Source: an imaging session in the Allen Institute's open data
# Inhibitory neurons of visual cortex answer a flash twice in a resting mouse

This mouse was supposed to lick whenever a picture changed. It did so for one change in 348, and it sat motionless for most of the hour. The session therefore shows what the inhibitory cells of primary visual cortex do when pictures keep arriving and the animal does nothing about them.

They often responded twice. A brief image drove one wave of activity, the signal dropped, and a third of a second after the image had gone, the population surged again in front of a blank screen. This rebound reached nearly nine in ten cells, depended less than the first wave on which picture had been shown, and weakened sharply when the mouse ran. It was strongest in a group of cells, common near the cortical surface, that needed both visual input and stillness to be fully active.

## The circuit and the experiment

Cortical inhibitory neurons come in several families. Parvalbumin cells restrain the firing of excitatory neurons, somatostatin cells inhibit their dendrites, and VIP cells mainly inhibit other inhibitory cells. Layer 1, the thin outermost layer, holds Lamp5 cells that act on the uppermost dendrites. In this four-month-old female, the calcium indicator jGCaMP8s was targeted to all the families together. Any assignment of a cell to a family below is a guess.

A two-photon microscope followed eight planes, each 400 µm wide and 35 to 305 µm deep, about 11 times per second. They yielded 441 cell bodies with usable signals, excluding likely duplicates between planes. Activity is given as ΔF/F, the percentage by which a cell's fluorescence exceeds its baseline. Excitatory cells were not recorded.

One of eight natural images appeared for 0.25 s every 0.75 s, with grey in between. It repeated several times and then changed. About 4% of flashes were omitted. Five minutes of grey screen came before and after the hour of images, and a short repeated film closed the session. In the usual training sequence this stage uses a second image set that the mouse has already met, although this animal's history was not available.

The mouse was fully still for 78% of the hour and ran for 6%, mostly in five episodes. Only 13 licks were registered in that hour, and none followed the five free drops of water at the start. It probably had no interest in the reward, but a badly placed spout cannot be excluded.

## 1. A dip and a rebound follow the image

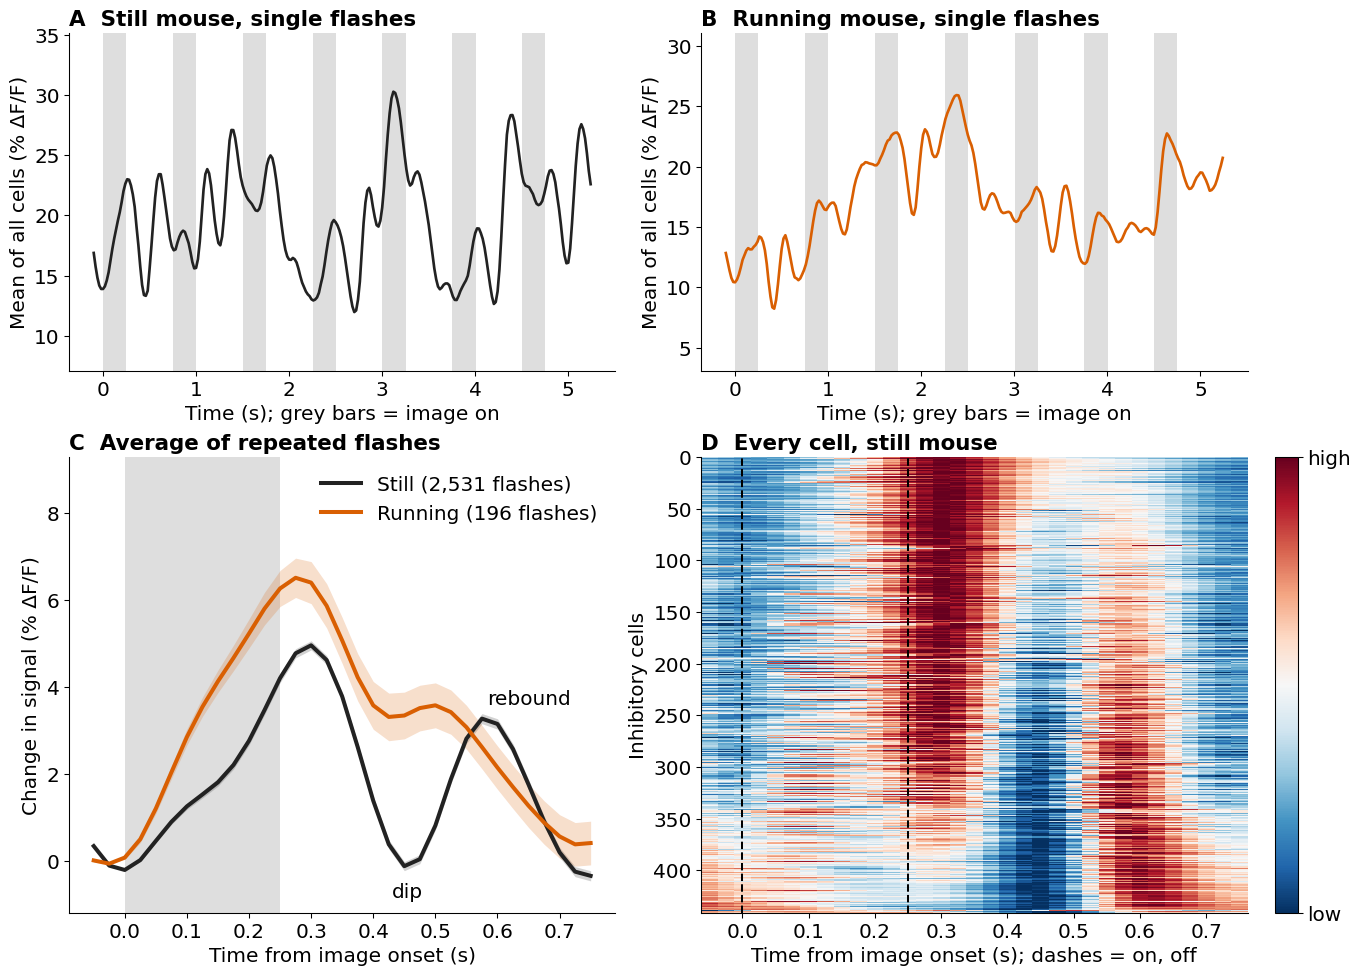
In the still mouse, the population began to respond about 0.05 s after an image appeared. Its signal peaked at 0.31 s, fell to a trough at 0.47 s and peaked again at 0.57 s. For repeated images, the first response averaged 4.1% ΔF/F. The rebound stood 2.9% above the troughs on either side, so it was no minor afterthought, and it is plain on single flashes.

Of the 441 cells, 382 (87%) showed a reliable rebound. The share was between 78% and 92% at every depth, and the peak fell between 0.55 and 0.59 s in all eight planes. The first response depended much more on depth. It averaged 2.6% ΔF/F in the top plane, was weakest at 75 µm (1.2%) and reached 7.9% at 305 µm. At 75 µm, two thirds of the cells climbed further in the rebound than in response to the picture. At 305 µm only about one in ten did.

The rebound did not come every time. A clear one, exceeding 2.5% ΔF/F, followed 57% of repeated flashes, against 2% of omitted ones. Its size rose and fell together in the upper and lower four planes (correlation 0.89), yet apart from slow trends one flash barely predicted the next (0.05). The imaged column seems to rebound as a unit, with a strength set largely afresh on each flash.

The surrounding mesh of inhibitory fibres rebounded too, but in 83% of cells the cell body brightened more than its surroundings, and in 75% that excess was itself reliable, so stray light is not a sufficient explanation. Brain movement is also unlikely: the wheel was still, and only a handful of cells deflected the opposite way. The probable cause is a shared loss and return of excitatory drive. Cells inhibiting one another in turn would not all dip and recover together.

## 2. The rebound behaves like a short-lived rhythm

The two peaks lie 0.26 s apart, which corresponds to about 4 Hz. But the image also lasts 0.25 s, so the rebound could simply be a slow response to its disappearance. Two observations suggest that the circuit supplies the tempo.

First, omissions left room for another cycle. When the last flash before an omission had produced a rebound, a third beat followed on schedule, at about 0.85 s, in 27 of 92 cases. Without a rebound, it did so in 4 of 52. A fourth beat almost never came. Second, sharp population bursts appeared during the continuous film, where nothing flashed on a fixed schedule. Seventeen of the 72 intervals between them clustered around 0.25 s, and only one fell in the next, equally wide range of intervals.

The rebound was less specific to the picture than the first response. On held-out flashes, the population's initial rise identified which of the eight images was shown 49% of the time. An equally long stretch of the rebound's rise did so 29% of the time, with chance at 12.5%, and some of that may be the tail of the first response. Every image could set it off, on 50% to 64% of flashes. The picture was not erased, however. Each repeated image held the cells at a characteristic set of levels, perhaps partly through lingering calcium, and these still identified it 99% of the time at the rebound's peak.

Electrical recordings have shown a 3–6 Hz rhythm in the visual cortex of awake, immobile mice, proposed as a counterpart of the primate alpha rhythm (Senzai et al., 2019). Visual stimuli can trigger such oscillations, which reduce neurons' responsiveness (Einstein et al., 2017). One account places the generator in the loop between thalamus and cortex (Nestvogel and McCormick, 2022). Another stresses cortical connections strengthened by familiarity (Gao et al., 2021). The rebound is probably one cycle of this rhythm, perhaps launched by the image switching off. This recording cannot locate its source, but it shows how widely the upper-layer inhibitory cells take part.

## 3. Running suppresses the rebound, and it thins out over the hour

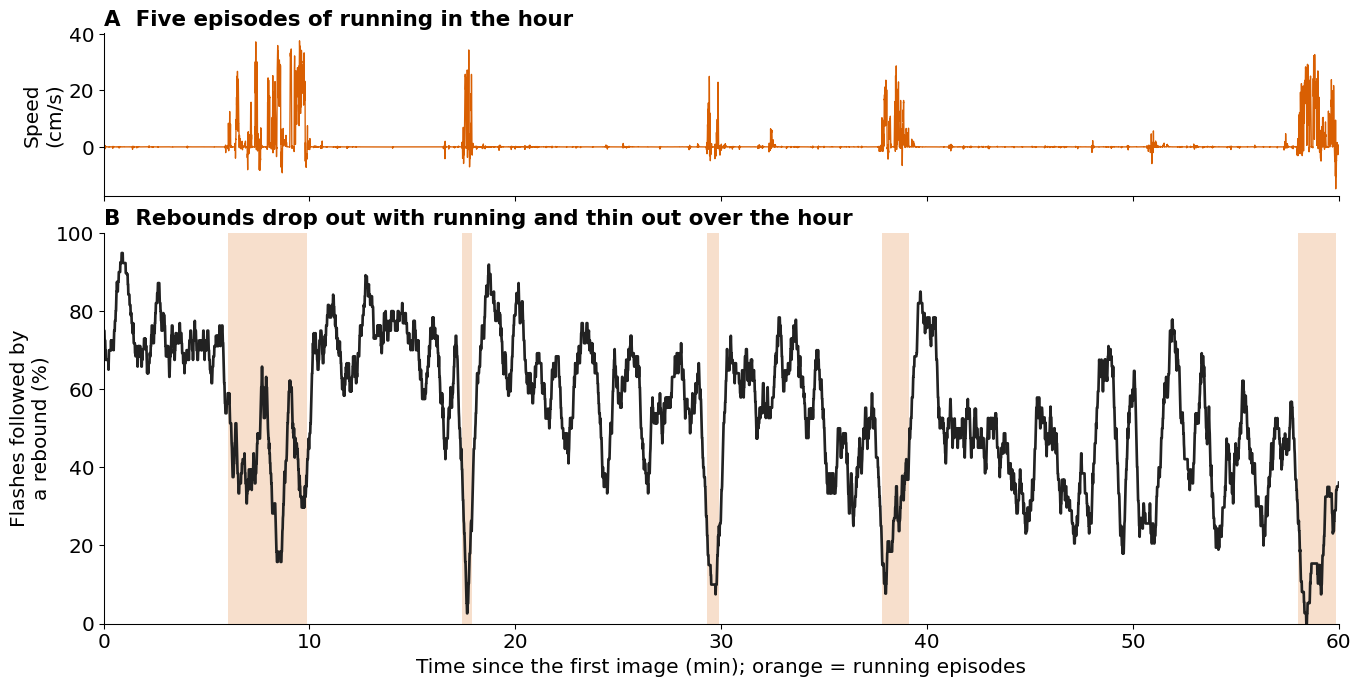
During running, clear rebounds followed only 14% of flashes, and their frequency fell in each of the five episodes. What remained came about 0.05 s earlier. Even measured at that earlier moment, it averaged 0.9% ΔF/F, under a third of its resting size. Meanwhile the first response grew from 4.1% to 6.0%. Running thus shifted inhibitory activity toward the time when the picture was on the screen.

Stillness did not guarantee a rebound. In the still mouse, it followed 73% of flashes in the first 20 minutes, 58% in the second and 42% in the last. Running appeared to refresh it for about a minute. Rebounds followed 71% of flashes in the minute after a run, against 53% once more than four minutes had passed, a difference that survives allowance for the overall decline.

The focal planes drifted by about 8 to 14 µm during the session, but a fading signal does not explain the decline. The same cells' first response grew from 3.1% to 5.0% between the first and last 20 minutes, and the rebound shrank at every depth.

One guess is that the rhythm needs an intermediate level of arousal, so that running lifts the circuit above that range and drowsiness lets it sink below. Slow habituation to the flashes is another possibility. No pupil measurement was available to separate them.

## 4. Two groups of cells trade places when the mouse runs

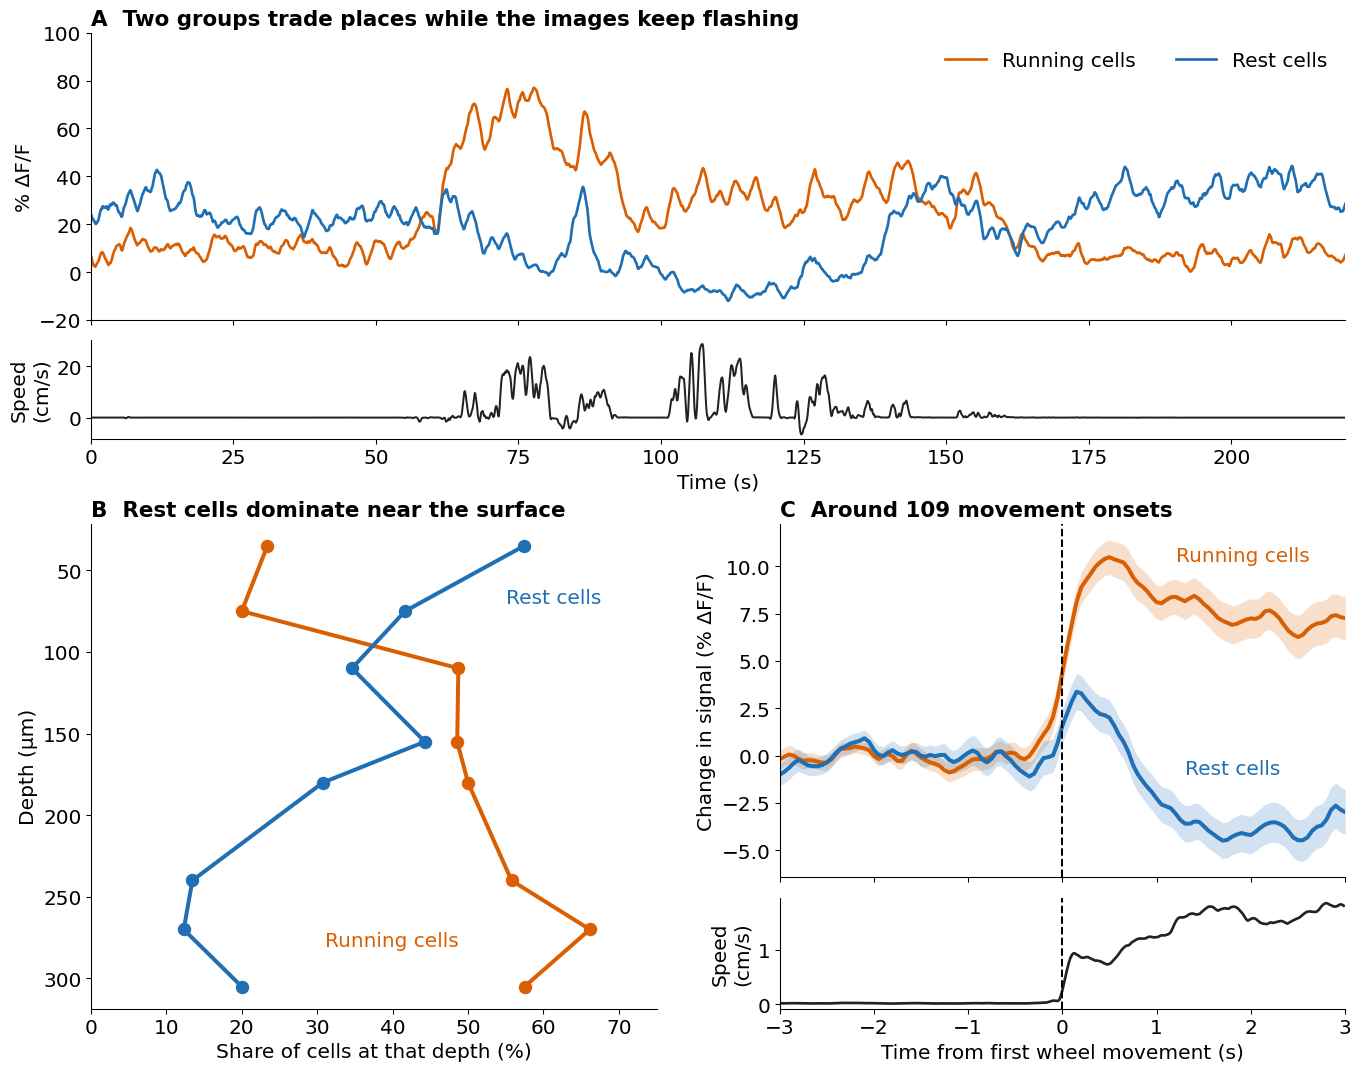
Running did not simply raise inhibition. During the images it excited 207 cells (47%), called running cells here, whose mean signal rose from about 10% to 46% ΔF/F. It suppressed 141 others (32%), the rest cells, which fell from 27% to 3%. Chance would put about 11 cells in each group. The groups are the two ends of a continuum, and cells kept their places on it from one episode to the next (correlations 0.76 to 0.91).

Depth mattered. In the two planes above 100 µm, roughly layer 1 and its border, 48% were rest cells and 21% were running cells. At 240 µm and deeper, the shares were 15% and 61%. Within a plane, a cell's nearest neighbour said nothing about its preference. That argues against local darkening by blood vessels, as does the fact that every rest cell lost brightness relative to its own surroundings.

Rest cells favoured the rebound, which reached 3.7% in them against a first response of 2.6%. Running cells showed the reverse, 2.3% against 5.1%. In all eight planes, the more running excited a cell, the weaker its rebound tended to be.

Unexpectedly, stillness alone did not fully drive the rest cells. About 82% of them were less active on the long grey screen than during flashes. On grey, running hardly changed them (14% still, 13% running), whereas the running cells rose as usual, from 13% to 45%. Nor did running lower them during the film (21% in both states). The mouse ran for only 31 s on grey and 13 s in the film, so these contrasts are provisional. Running may remove a drive that the flashes give these cells only in the resting state.

Other work shows that the effect of running on inhibitory cells depends on visual context (Pakan et al., 2016). Bugeon et al. (2022) found that genetically identified inhibitory types lie along an axis from those active in oscillating rest to those active in arousal, and that the axis tracks their acetylcholine receptors. Lamp5 cells on average preferred running in that study, which makes the suppression near the surface notable here. One Lamp5 subtype did prefer oscillating rest, however, and it is a candidate for the superficial rest cells. The running cells probably include many VIP cells.

## 5. Running cells rise with the first twitch, and rest cells fall later

The two groups did not switch at the same moment. The session held 109 movement onsets after several quiet seconds, most of them brief twitches. Running cells climbed together with the first small movement of the wheel, starting at most about 0.2 s ahead of it. They averaged 9% ΔF/F above their earlier level in the following second, and they rose on 94 of the 109 occasions. They gave no earlier warning: between 0.5 and 0.1 s before the wheel stirred, they were up by only 0.6%, within the range of chance.

Rest cells first rose briefly as well, by about 3%. They dropped below their earlier level only after about 0.7 s, and were down by about 4% between one and two seconds after onset.

This order fits an arousal or motor signal that accompanies even slight movement and lifts the running cells, with the rest cells then being inhibited or losing their rhythmic drive. The delay does not prove such a connection, because calcium signals fall more slowly than they rise. Licks were too rare to study in the same way.

## 6. The cells register changes that the mouse does not report

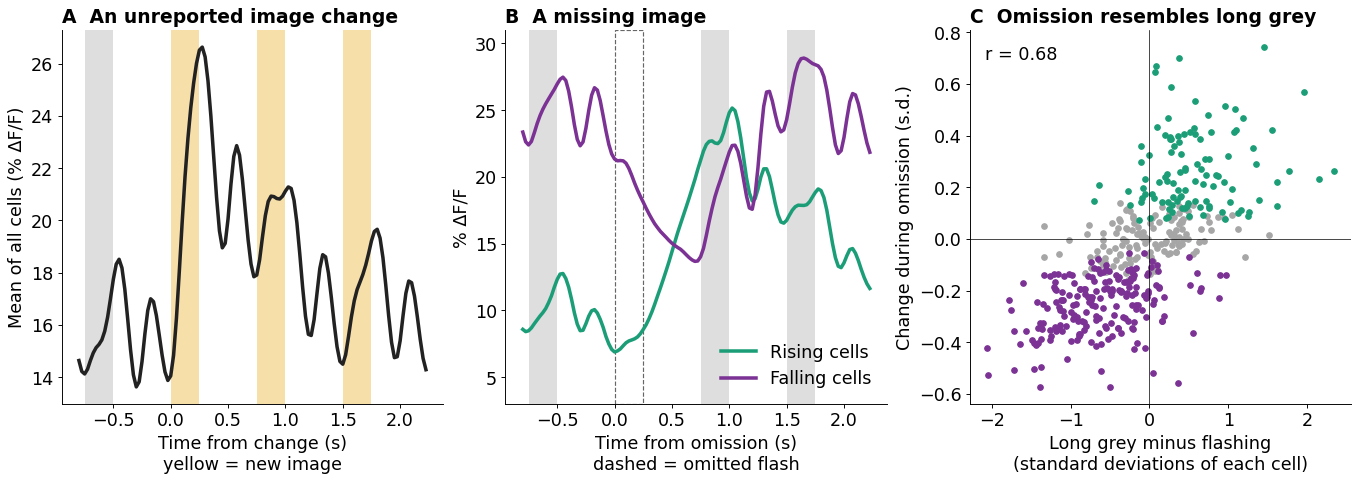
In the still mouse, a changed image evoked 12% ΔF/F, nearly three times the response to a repeat. The enhancement was reliable in 415 cells (94%), comparing each picture with its own repeats, and most of it was gone two flashes later. On held-out trials, the population distinguished 82% of single changes while mistaking only 5% of repeats for changes. It identified the new picture 87% of the time.

None of this reached measurable behaviour. The wheel moved no more often after changes than after repeats (5% against 6% of occasions). A strong change signal in these cells therefore needs no report or immediate reward, and it is not enough to produce a response. The simplest mechanism is adaptation: inputs used by the repeated picture weaken, and a new picture arrives through fresh ones. The contrast looked smaller during running (7.8% against 6.0%), but only 23 changes occurred then.

## 7. A missing image moves cells toward their grey-screen state

When a flash was omitted in the still mouse, 107 cells (24%) ramped up and 203 (46%) declined. On held-out omissions, rising cells climbed from 7% to 21% ΔF/F by the time the next image arrived, with most of the climb coming after the missing flash would have ended. Of the 107, 78 were running cells and only 11 were rest cells, although the wheel stayed quiet. Three quarters of the rest cells declined.

VIP cells are known to ramp during omissions of familiar images in this task (Garrett et al., 2020), and it is tempting to read such ramps as expectation. Here a plainer reading fits. Of the rising cells, 88% were also more active during minutes of grey screen, when no image was due, than during flashing. Across all cells, the omission response closely followed this preference for grey (correlation 0.68 for the later grey period and 0.63 for the earlier one). The flash train seems to hold these cells down, and a gap releases them.

The rhythm may contribute to that restraint. The ramp was half as large when the preceding flash had produced a rebound (6.1% against 12.8%), a difference not explained by time in the session. Inhibition from cells recruited by the rebound could delay the recovery, or a momentary dip in arousal could cause both effects. An additional expectation signal is not ruled out.

## 8. The groups persist without images, but the rhythm does not

On the grey screen, with the mouse still, the cells kept fluctuating together. The largest shared pattern, 19% of the variance, raised and lowered almost all of them at once. The second, 9%, set running cells against rest cells. A cell's part in that pattern predicted its response to real running during the images (correlation 0.71). The two groups were not strict opponents, however. Pairs of rest cells correlated at 0.25, pairs of running cells at 0.19, and mixed pairs still positively at 0.10.

Pairs that fluctuated together on grey also varied together from flash to flash (the two sets of correlations matched at 0.63). The same shared inputs, probably related to brain state, thus seem to act with and without images. The match to shared picture preferences was weak (0.12), but eight pictures are too few to show that those preferences are unimportant.

Sharp population bursts did occur on grey, about 9 per minute against 88 during flashing, but they came singly. Only 2 of 65 intervals fell near a quarter of a second. The rebound is therefore unlikely to be an ongoing oscillation that the flashes merely reset. In this mouse, it seemed to need visual input to set it going.

## What this adds up to

In one mouse on one day, behavioural state set both the timing of inhibitory activity and the cells that carried it. During running, activity gathered around the image and shifted toward deeper cells. At rest, more than half of the flashes launched a second wave through the whole imaged column, and a different, more superficial group was active. If those cells inhibit the uppermost dendrites, the resting cortex may be periodically shutting out feedback from other areas between pictures. That is a guess. What the recording does establish is that the grey gap between images is not a quiet baseline for these cells.

